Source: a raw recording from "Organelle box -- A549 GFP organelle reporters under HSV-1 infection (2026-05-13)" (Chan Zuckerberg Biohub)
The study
Live A549 human lung adenocarcinoma cells, each well carrying one GFP-tagged organelle marker, were left uninfected or infected with mCherry-tagged herpes simplex virus 1 (HSV-1) at MOI 3 and imaged on a spinning-disk confocal.

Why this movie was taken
It is one of 15 infected fields (well B5) filmed with this marker; 8 uninfected fields (well A5) are the control. Four panels show one field. Top left: GFP-tagged RPL36, a ribosome marker, as a maximum projection that may not span the cells' whole depth. Top right: label-free phase reconstructed from brightfield, one plane. Bottom left: the virus's mCherry, which fills infected cells, one plane. Bottom right: Hoechst (DNA), one plane. There are only 8 frames, at 0, 3, 6, 9, 12, 15, 18 and 21 h after virus was added; cells can move, divide or detach unseen between them. Scale 0.352 µm per pixel. Fluorescence is shown with gamma 0.7 and fixed contrast, and the brightest parts can saturate. Bleaching, drift and focus are not corrected. Fields of one well may overlap and are not independent replicates. The field was not chosen for what it shows.

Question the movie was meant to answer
Do the ribosome marker, the viral mCherry signal, the DNA stain and cell shape change over 21 h after virus is added, and if so when and in which cells?

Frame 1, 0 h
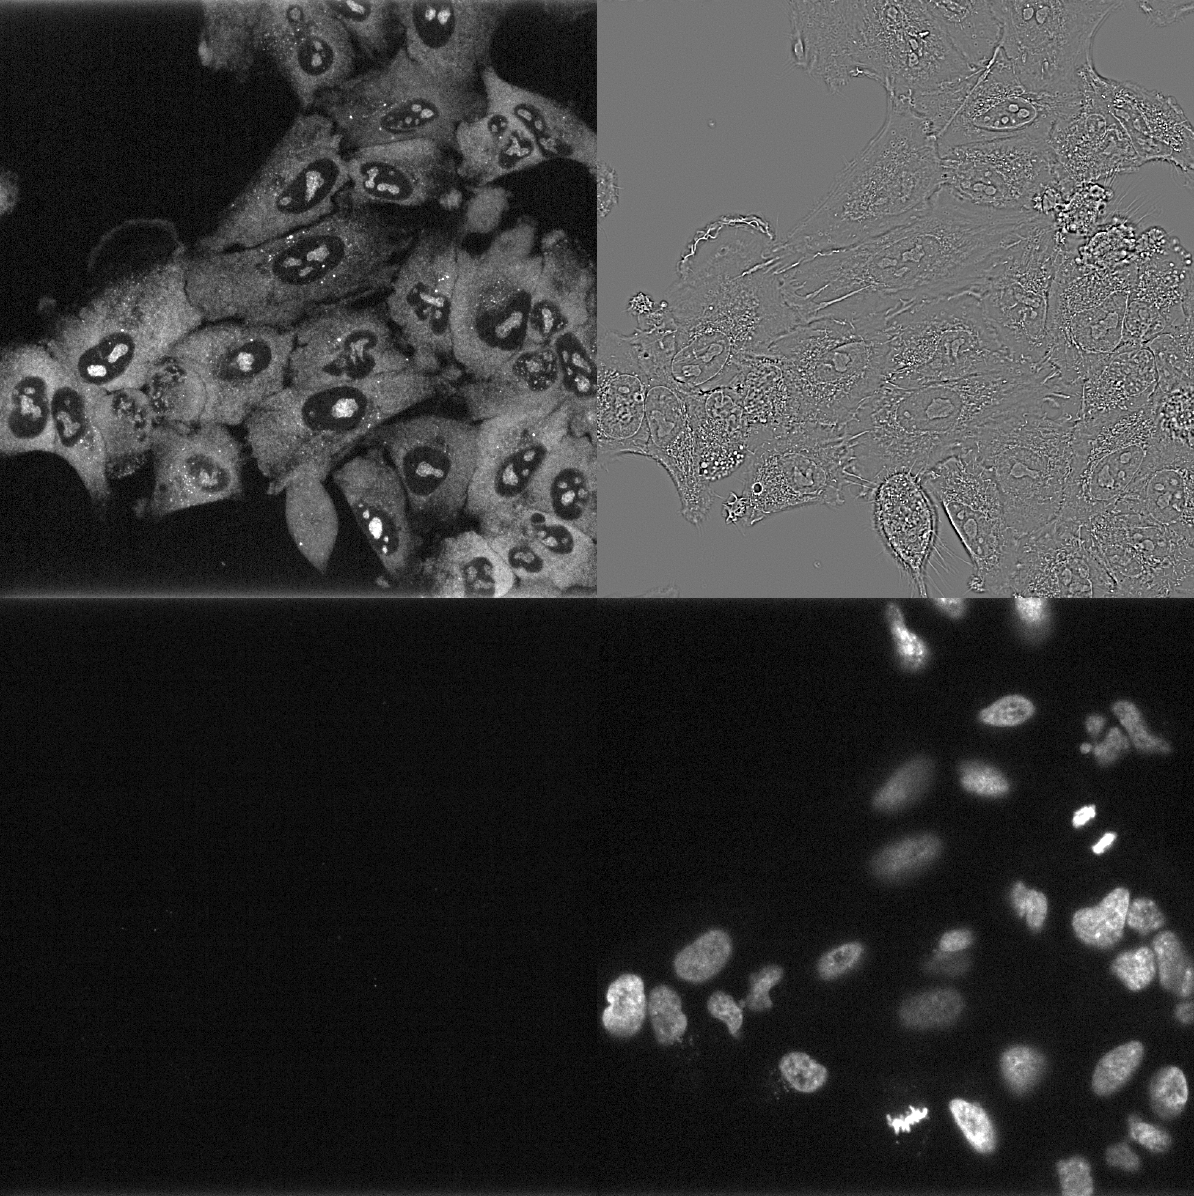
These A549 lung carcinoma cells make ribosomes in two places, and tagged RPL36, a large-subunit protein, reports both. Ribosomal proteins are made in the cytoplasm, imported into the nucleus and assembled with rRNA in nucleoli, and the subunits are then exported to translate mRNA. RPL36 accordingly fills the cytoplasm and concentrates in one to several nucleoli per nucleus, leaving the nucleoplasm dark.

HSV-1 has no ribosomes, so it must use the host's. In other work, it takes over the nucleus for transcription and DNA replication, pushes host chromatin to the margin, alters nucleoli and degrades many mRNAs through its vhs protein. The experiment asks whether such changes reach the ribosome marker, and whether they follow mCherry cell by cell.

At 0 h no cell shows mCherry above background, as expected before viral genes have been expressed; this cannot tell which cells will be infected. Cells are mostly flat and attached, in a patchy sheet beside bare substrate. The culture is cycling: one cell has a condensed metaphase-like plate and evenly spread RPL36 without nucleoli, which normally disassemble in mitosis, and another has two separated chromatin masses, in anaphase or telophase. Several lobed or fragmented nuclei and some granular, vacuolated cells are already present, so these features alone cannot later be blamed on virus.

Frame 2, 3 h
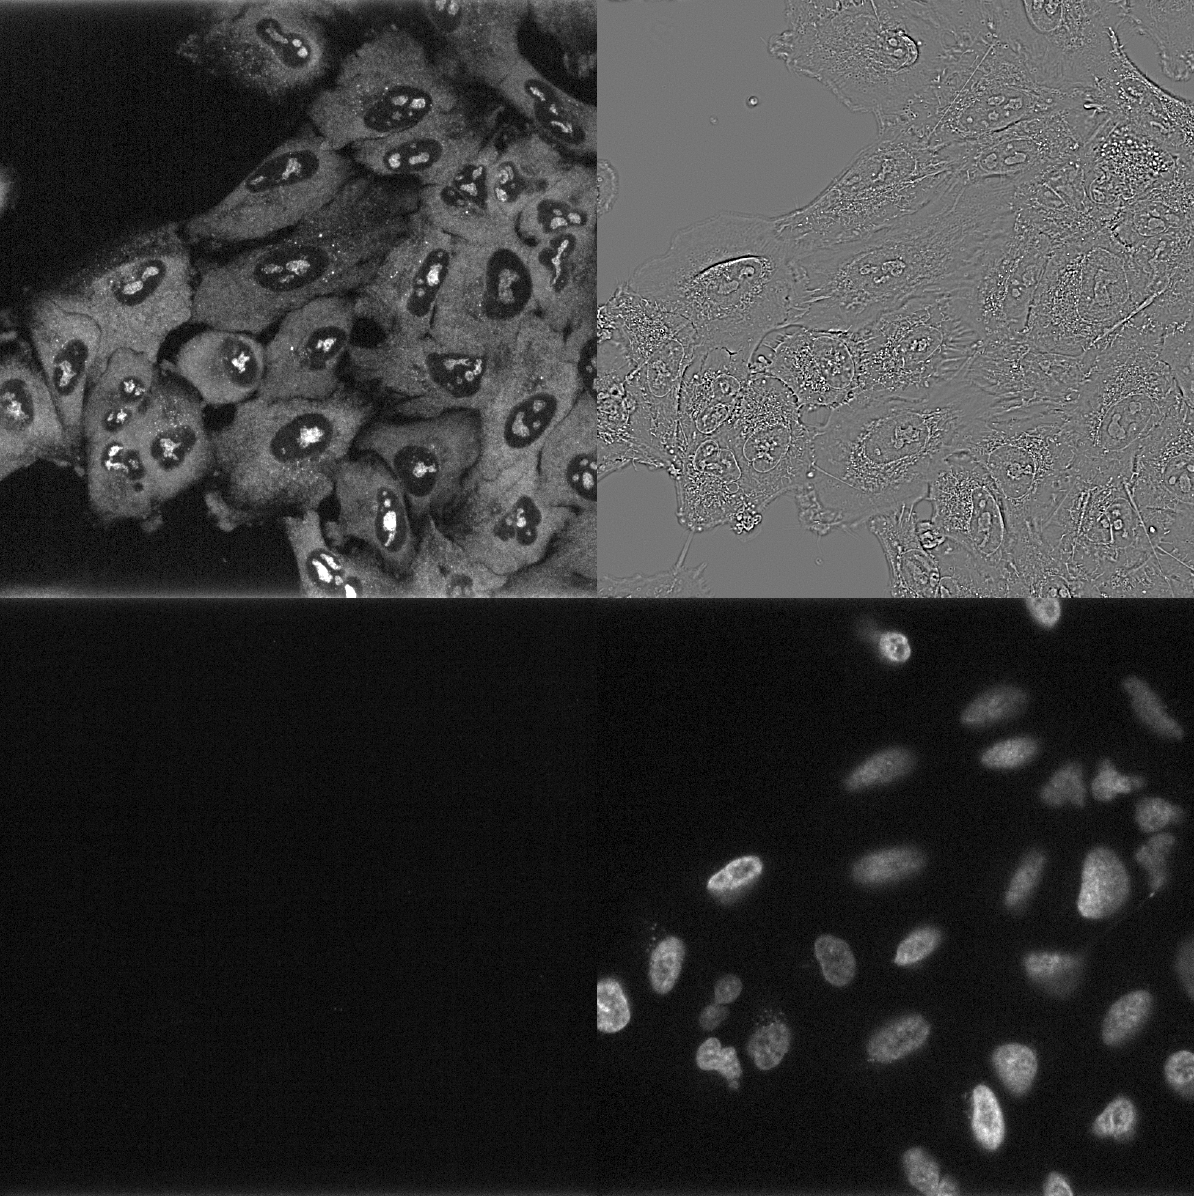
Infection is not yet detectable as viral gene expression: no cell shows mCherry above background at 3 h. HSV-1 could already have entered and begun its immediate-early program, since the reporter must be transcribed, translated and matured before it is seen.

The host cells still look busy with their own cycle. The metaphase plate and the separating chromatin masses are gone, and nuclei with strong nucleolar RPL36 now lie near both sites. These are probably daughters that left mitosis and rebuilt nucleoli, though the 3 h gap prevents certain tracing. The rounded dividing cells have given way to flatter ones, and the sheet has rearranged and stayed attached.

RPL36 still fills the cytoplasm and marks nucleoli against dark nucleoplasm, so ribosome distribution is not grossly altered. Two nuclei show a brighter Hoechst rim around darker interiors. Early chromatin margination is possible, but nucleoli that exclude DNA, or a changed focal plane, could look the same.

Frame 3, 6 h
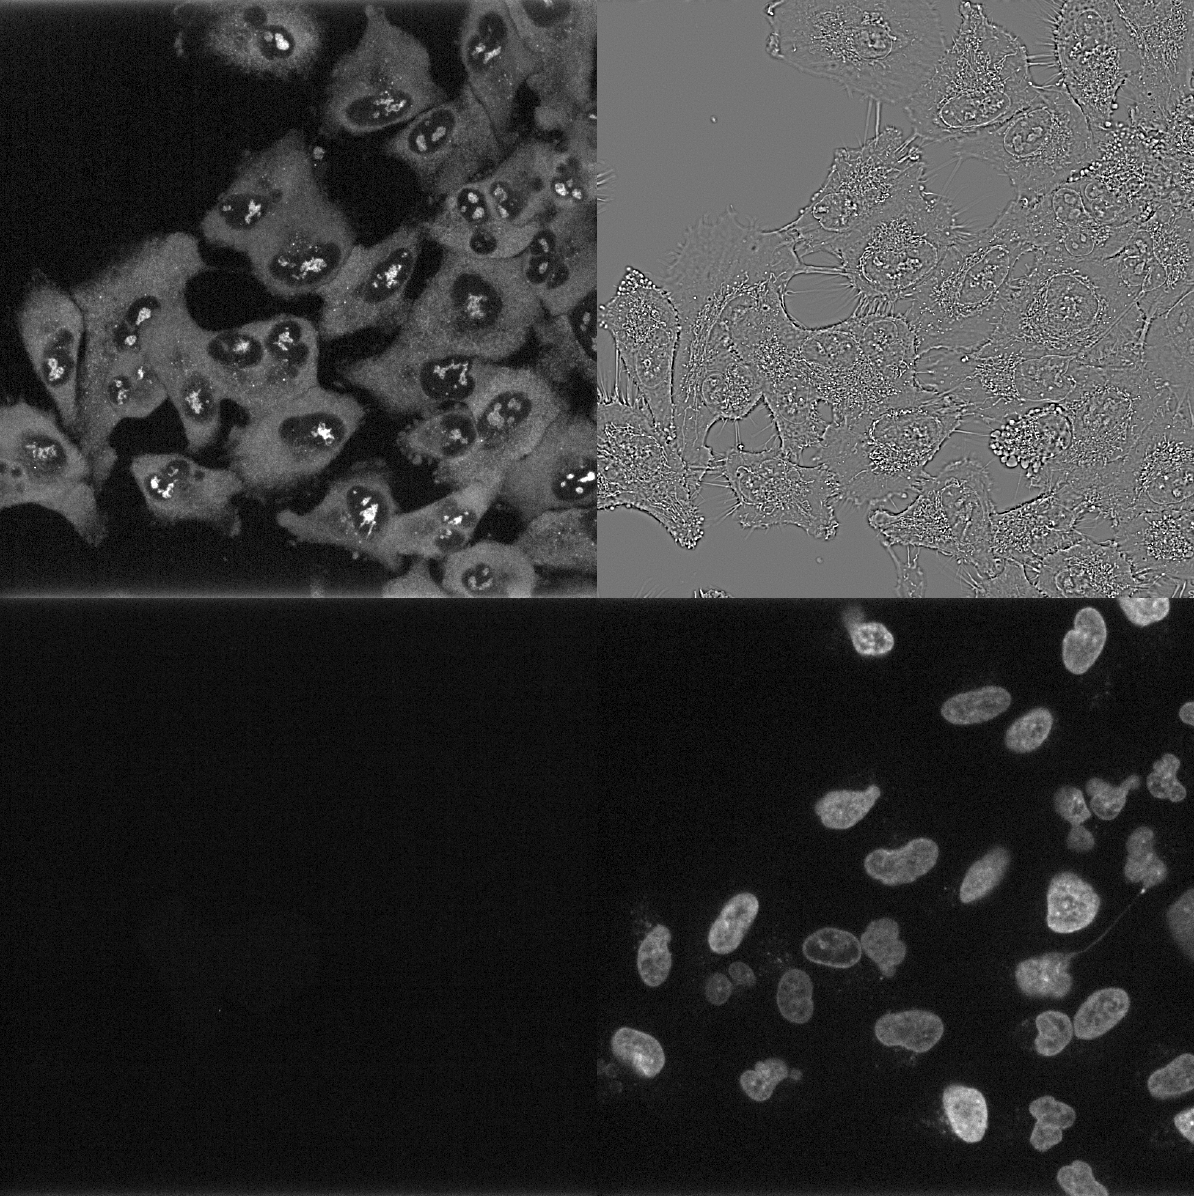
The host cells are changing shape just as viral reporter expression begins in one of them. They have pulled in their margins, opening gaps in the sheet and leaving thin retraction fibres attached to the substrate; one cell has become compact and blebbed. Uninfected fields spread over more substrate in the same interval, whereas cell cover shrinks here and in two other fields of this well. The retraction therefore goes with the infected well, although most cells show no mCherry. Undetected early infection could weaken adhesion; a difference between the two wells is not excluded.

A very faint mCherry haze, absent at 3 h, fills the outline of one large cell and stops at its neighbours' nuclei. About three nuclei lie within it, and one has a Hoechst-rich rim around a largely DNA-poor interior, as expected if replication compartments push chromatin outward. This is the first detectable viral expression, and those nucleoli still hold RPL36. The clearest rimmed nucleus at 3 h probably now looks evenly filled, which weakens the earlier hint of margination.

RPL36 remains cytoplasmic and nucleolar everywhere. Its slight cytoplasmic dimming is matched in uninfected cells, so it is probably bleaching. Many nucleoli look lacy, but the number and compactness of their pieces overlap with uninfected cells. A DNA thread between two nuclei, faintly present at 3 h, is probably a bridge from faulty division.

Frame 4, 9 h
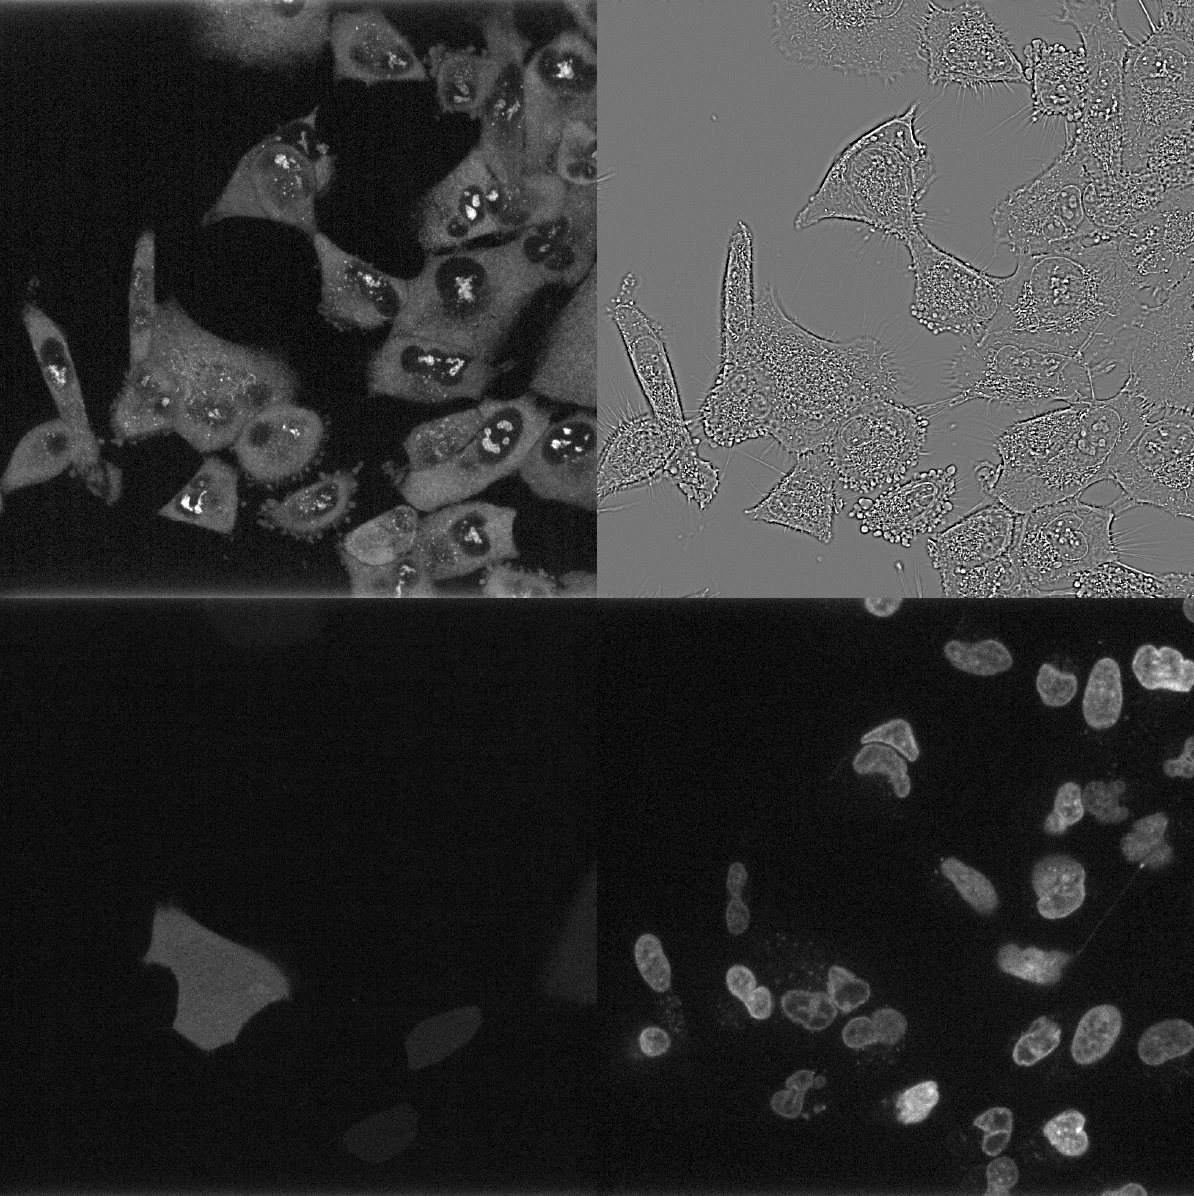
HSV-1 gene expression is now unmistakable. The large cell with the faint haze at 6 h fills with mCherry, while a few others are just becoming detectable. The staggered onset suggests that cells differ in viral dose, entry time or permissiveness. The large cell's outline includes at least two, probably three, nuclei with Hoechst-rich rims and DNA-poor interiors; at least two fainter positives share this pattern. That supports replication compartments displacing host chromatin, though viral DNA was not labelled.

In these cells RPL36 no longer clearly outlines most nuclei as dark, although one hollow nucleus of the large cell still excludes it. There, nucleoli are reduced to small spots among granules and a fine meshwork of threads. Nucleolar breakdown could release RPL36, or slowed assembly could strand it; cytoplasm over the nucleus in the projection could also mimic this. Several mCherry-negative cells look similar, perhaps infected below detection. Others keep bright nucleoli in dark nucleoplasm.

Retraction has worsened: cells are spindly, compact or blebbed, many without mCherry, while uninfected fields keep spreading. At one free edge a rounded body with its own nucleus and nucleolar RPL36 now lies inside or on another cell, whose nucleus is pressed into a triangle. This could be a cell-in-cell arrangement, or overlap of two retracting neighbours.

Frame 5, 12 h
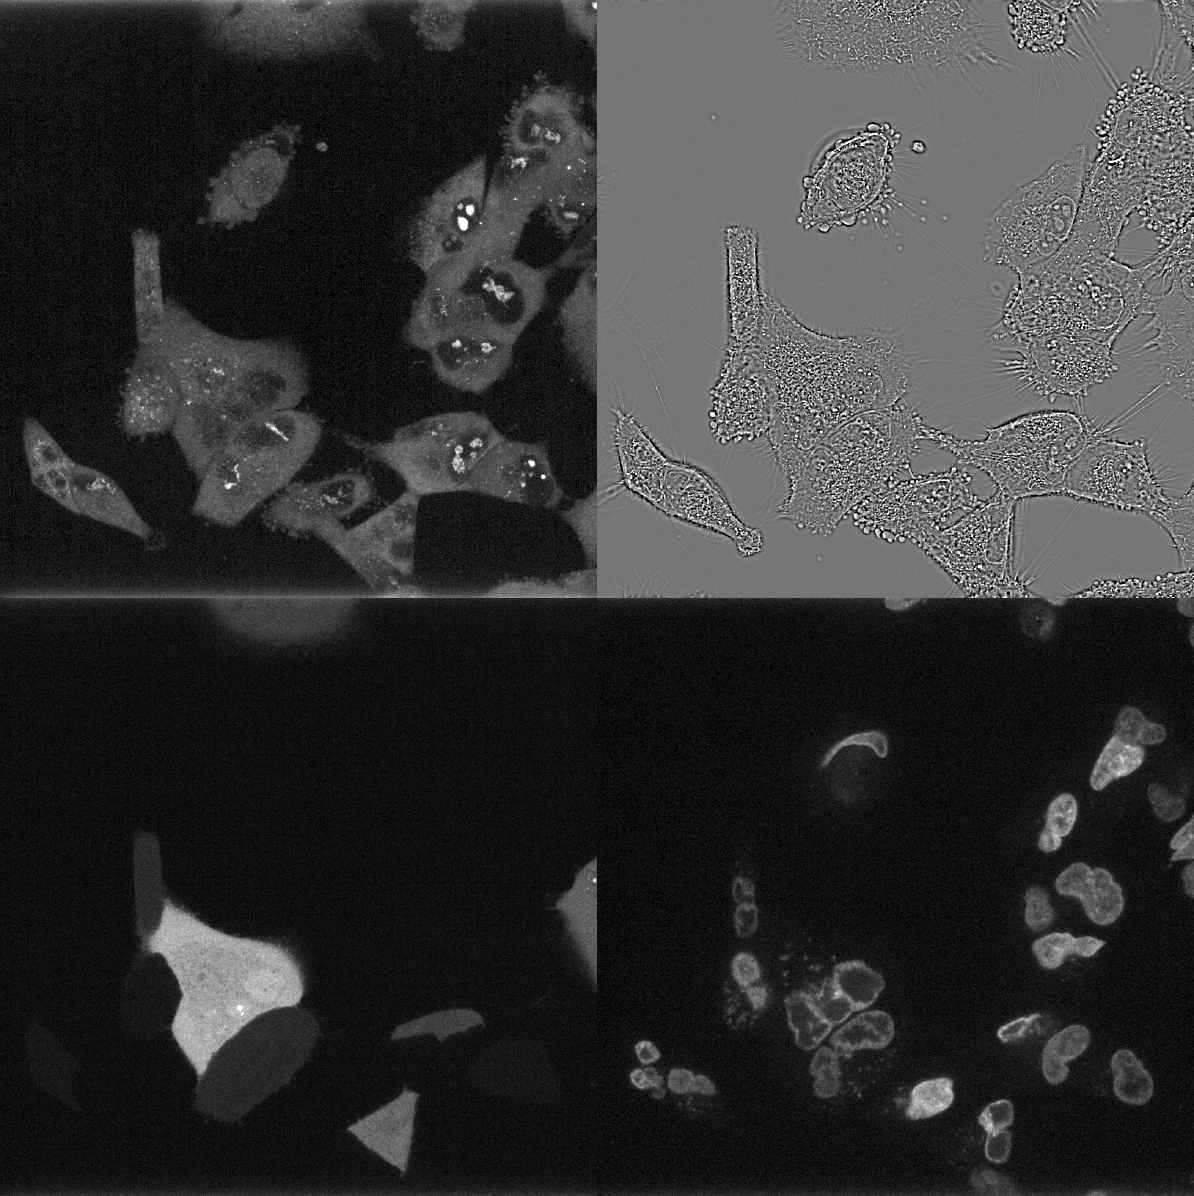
HSV-1 gene expression is spreading through the field on staggered schedules. The large infected cell fills much more strongly with mCherry, the other positives at 9 h have brightened, and several neighbours show a faint signal for the first time. Late arrival, lower dose or local spread from the first cell could all explain that clustering.

The large cell's nuclei have hollowed further, leaving Hoechst rims around dark interiors, as expanding replication compartments would. One excludes RPL36 clearly while lacking bright nucleoli, as does the nuclear region of another strong positive; the apparent filling of nuclei at 9 h was therefore transient or partly overlying cytoplasm. Its weakly positive neighbour has a rimmed nucleus yet keeps rod-like nucleolar RPL36, suggesting that chromatin displacement can precede nucleolar loss. Most mCherry-negative cells keep bright nucleoli.

The nested, mCherry-negative pair is now isolated, shrunken and blebbed. A thin crescent nucleus wraps the edge of the rounded body, whose own DNA is faint and probably out of focus. The crescent is what an enclosed or overlying cell would do to its host's nucleus, so it is not by itself a sign of death; stress, abortive infection or early death remain possible. Bare substrate has widened through retraction, movement or detachment, in contrast to uninfected fields, where cells continue to cover it.

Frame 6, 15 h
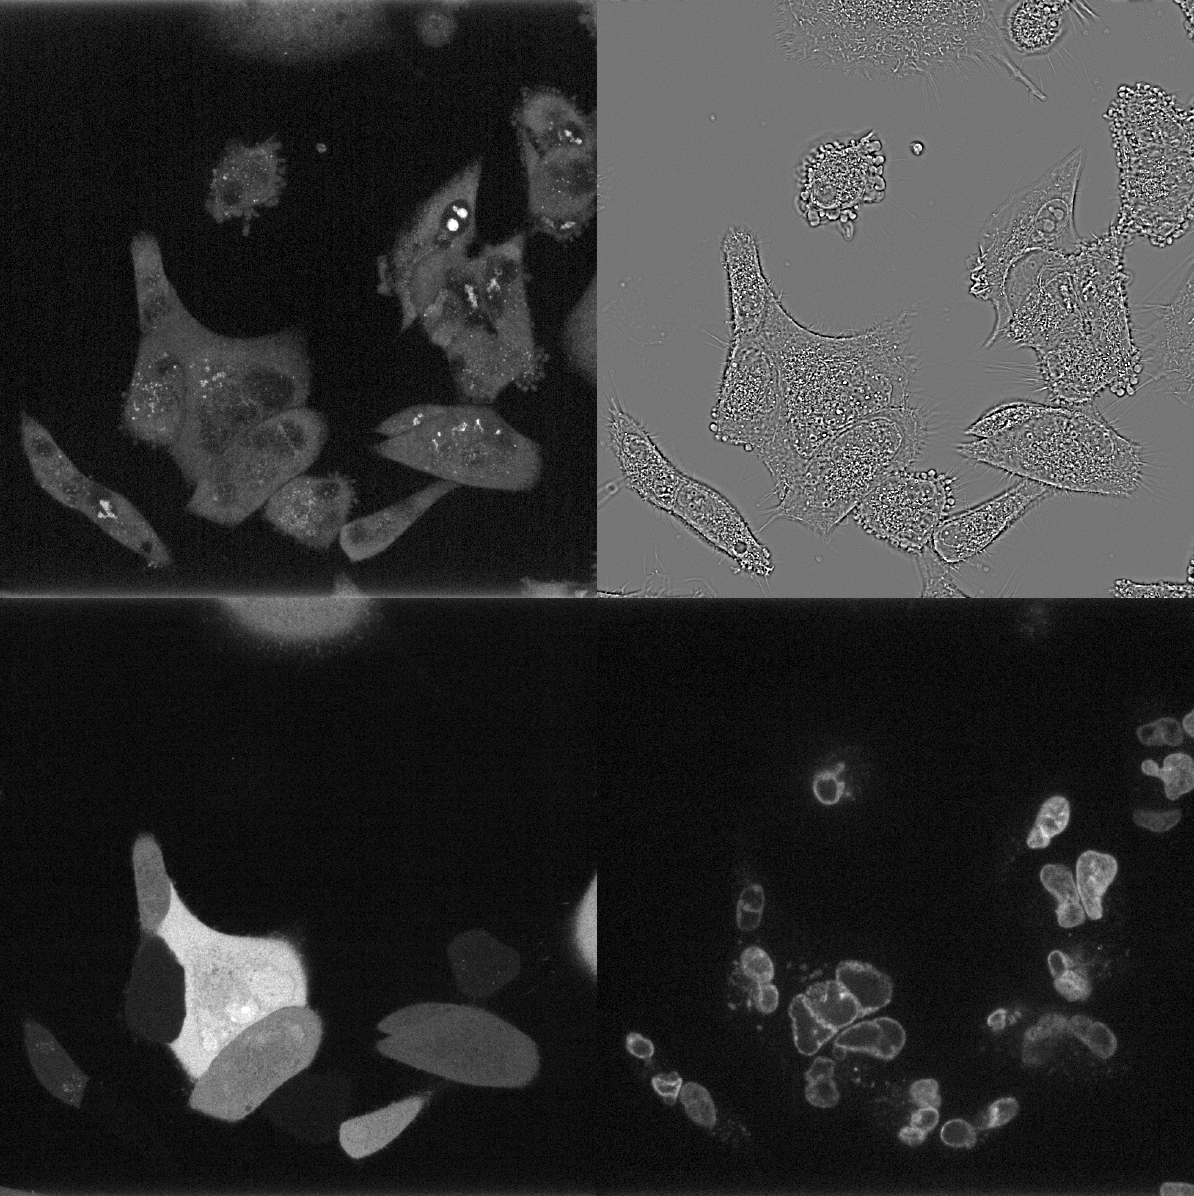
Infection now advances in several cells at once, and nucleolar loss follows it. The large cell's neighbour, weakly positive at 12 h with rimmed chromatin and rod-like nucleoli, brightens strongly in mCherry and loses those rods, leaving hollow nuclei that exclude RPL36. This supports chromatin displacement before nucleolar loss in that cell. In a touching spindle-shaped pair, the mCherry-positive partner lacks bright nucleoli and has gained small mCherry puncta, while the negative one keeps its nucleoli. The order is not universal: a newly faint positive on the right has already lost its bright nucleoli.

Two touching cells with different mCherry levels at 12 h now match so closely that they look like one notched body. A contact line still separates them in phase, and the thin cell's mCherry has hardly changed since 12 h, so its neighbour has probably caught up by its own expression rather than by fusion. In the larger cell RPL36 loses its clear nuclear exclusion and scatters into small foci; cytoplasmic overlay could contribute.

The isolated nested body shrinks and blebs further. Its in-focus DNA is now a small ring with fragments, while its mCherry is at the edge of detection. This could be degeneration of the enclosing or enclosed nucleus, so whether either cell is dying remains open.

